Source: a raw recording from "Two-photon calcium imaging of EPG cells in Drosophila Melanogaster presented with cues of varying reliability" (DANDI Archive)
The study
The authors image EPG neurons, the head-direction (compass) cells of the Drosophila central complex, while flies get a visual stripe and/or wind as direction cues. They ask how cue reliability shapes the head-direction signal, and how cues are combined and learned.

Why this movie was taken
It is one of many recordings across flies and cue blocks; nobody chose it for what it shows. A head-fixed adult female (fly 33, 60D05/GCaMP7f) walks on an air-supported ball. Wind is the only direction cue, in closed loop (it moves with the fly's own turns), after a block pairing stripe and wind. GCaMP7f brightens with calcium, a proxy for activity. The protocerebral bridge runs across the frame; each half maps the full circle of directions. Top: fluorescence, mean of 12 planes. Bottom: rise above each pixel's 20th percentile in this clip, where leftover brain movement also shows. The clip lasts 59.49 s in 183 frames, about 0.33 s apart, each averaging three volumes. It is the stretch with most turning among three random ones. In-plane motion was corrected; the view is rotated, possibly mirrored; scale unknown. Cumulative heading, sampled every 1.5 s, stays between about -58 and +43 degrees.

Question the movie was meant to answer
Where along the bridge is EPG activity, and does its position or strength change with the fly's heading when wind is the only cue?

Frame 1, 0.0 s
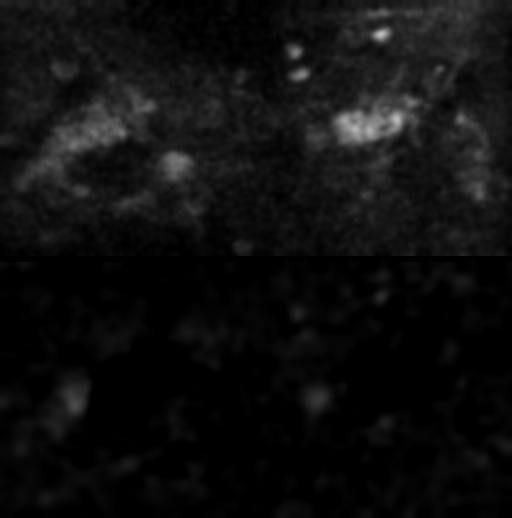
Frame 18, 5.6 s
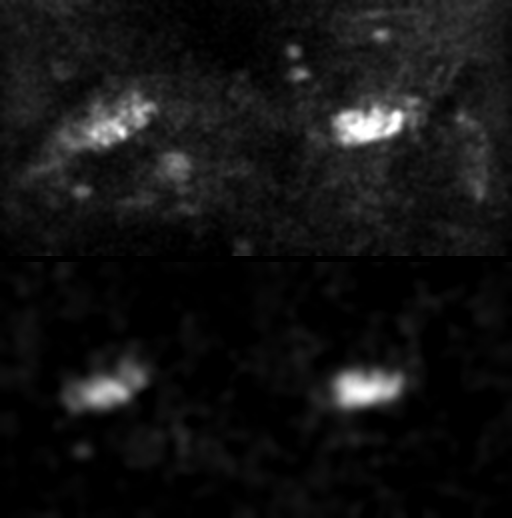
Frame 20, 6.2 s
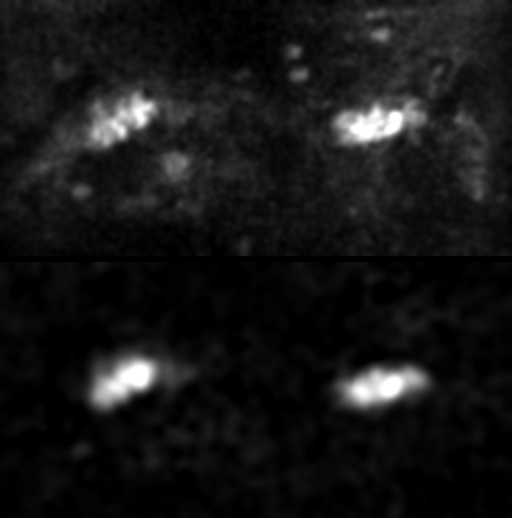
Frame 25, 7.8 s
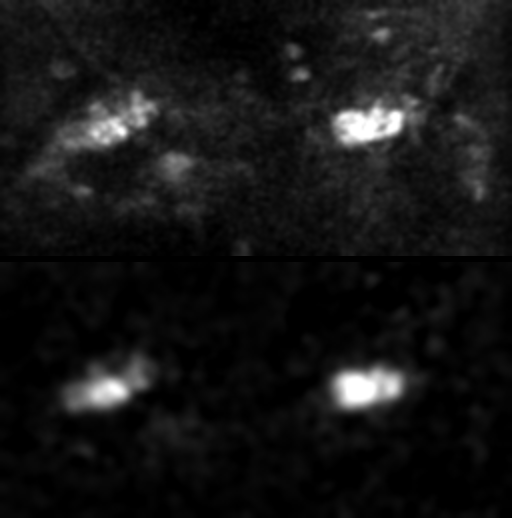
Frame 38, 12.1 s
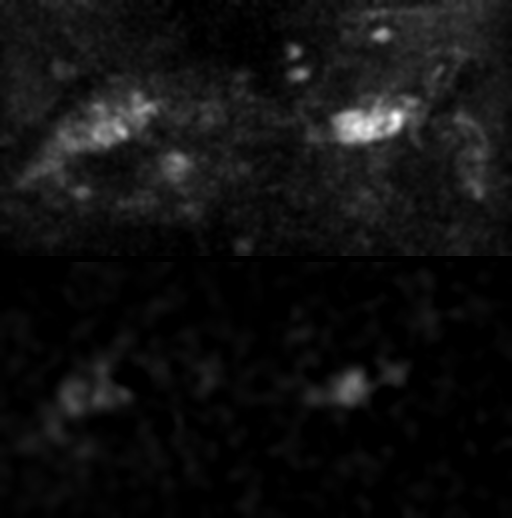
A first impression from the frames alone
The same weak EPG pattern returns at the same heading about 40 s later, after a wide excursion. Seen: in the quiet state at 44.1 s, weak calcium sits at the lateral site in one half and at the midline-facing end of the other, with a sharp edge against tissue below its own baseline. This closely matches 1.6-4.9 s. Heading is near 0 in the first period and +2 degrees in the second. Between them the fly turned to about -57 and +37 degrees, and other pauses (13-18 s, 31-36 s) left the weak bump elsewhere. Inference: the bump-to-heading offset was kept, or restored, over about 40 s with wind as the only external cue, and this is readable even when the bump is weak. The notes compare the pauses as different positions but do not use this repeat, which works as an internal replicate. Self-motion integration alone could also give it over so short a time.

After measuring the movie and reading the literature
Weak compass pattern recurs at one revisited heading
When a fly came back to nearly the same direction about 40 seconds later, its compass cells again showed much the same weak activity pattern, as expected of a working compass, but this is one revisit and the clip cannot show whether wind was responsible.

The fruit fly's compass cells (EPG neurons) form a patch of activity, the bump, whose place in each half of the protocerebral bridge stands for the fly's direction. The first reader noticed that a weak bump at the start seemed to return about 40 s later at nearly the same heading.

Two limits come first. Wind's part cannot be tested, because the clip has no wind-off or rotated-wind stretch. And the wider relation between pattern and heading in this clip rests on one large excursion: without 28-38 s it vanishes (rho +0.06 to +0.08).

What is seen is one revisit of one. The patterns at 0-4.9 s and 43.5-45.1 s correlate at 0.93, and at 0.96 in each half. The second is a weaker copy: the left lateral-to-central ratio is 0.86 instead of 1.35, against 0.34-0.64 in the other pauses. It is second among 147 later windows, and still 0.72 once overall activity is removed. Averaging 12 planes and three volumes blurs depth and fast change but would not be expected to build a pattern that recurs in both halves (inference). In-plane movement is too small, and surrounding tissue does not repeat; axial movement cannot be tested. The sharp edge comes from display clipping. The clip was picked for turning, and both pauses were chosen by eye.

Across five hand-set pauses, likeness falls with heading difference (p=0.017), but not significantly without the far pause (p=0.083-0.21) or after activity is regressed out (p=0.19). Most rule-set pauses fail too: 3, 2 and 1 of 15 rules reach p<0.05 for the three pattern measures. Headings of -12 and -33 degrees decode to nearly the same place, and unit-gain offsets scatter by more than 100 degrees. Some active moments at the revisited heading look opposite.

Support comes from elsewhere. In four other movies with such pairs, 9 of 10 low-turning pairs at the same heading are alike (r at least 0.69), against 6 of 39 pairs at other headings in five movies. The general relation holds in 4 of 5 other movies and fails in one, a naive wind block.

Ordinary compass tracking is therefore the likeliest account (about 70%), with chance return after drift the main alternative (about 20%). EPG cells track heading in darkness, with drift, so self-motion could suffice. The source paper already states that the bump stays put in a still fly and tracks heading with a fairly constant offset; in the text read it does not compare quiet revisits, and it leaves immobile times out of accuracy. This is a small example of known behaviour.

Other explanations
(1) Self-motion integration alone, a cause within the main explanation rather than against it: not excluded, as no wind-off or rotated wind exists in the clip. About even odds it would suffice (inference).
(2) Offset drifted and came near its old place by chance: one revisit, scattered offsets, relation dependent on one excursion. About 20%.
(3) Low-activity state: activity rises with turning (rho 0.62), so pauses share dim bumps. Against: A-D stays 0.72 after regression. For: the regressed five-pause relation is no longer significant (-0.27, p=0.19). About 8%.
(4) Motion or focus: off-bridge structures barely move in plane and do not repeat; axial motion cannot be tested in a 12-plane mean. About 2%.
(5) Clipping: accounts for the edge, not the site, which unclipped ratios show.

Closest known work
PMC12321575 (opened, nearest): same dataset; same closed-loop wind, stable bump-heading offset, bump stable during immobility. Differs: block-level offset statistics, immobile points excluded, no quiet-revisit comparison. Left as new: only this one-clip example.
PMC5440168 (opened, find passages): EPG bump tracks heading in darkness with some drift and larger slow shifts; supports the self-motion rival. Differs: no wind.
PMC10881393 (seen in search only): EPG activity as moment-to-moment heading estimate.
PMC7507644, PMC4704792 and PMC6320684 were tried but are not in the open collection; not read, so no claim rests on them.

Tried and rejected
Phase from z-scored log patterns: rejected, because subtracting an active-dominated mean flips phase in bright frames. All-frame likeness was significant before exclusion (log -0.21, dF/F -0.35) but not after removing 28-38 s. By activity half: dim half -0.42 log, -0.58 dF/F (p=0.037), bright half -0.33 and -0.40 (p=0.019); without 28-38 s none of the six tests reaches p<0.05 (lowest 0.074). A looser pause rule gave rho -0.46, p=0.13, and r=0.72 for the near-equal pair. Bridge paths were hand-drawn, period is uncertain (about 240-280 px), heading is known only every 1.5 s.

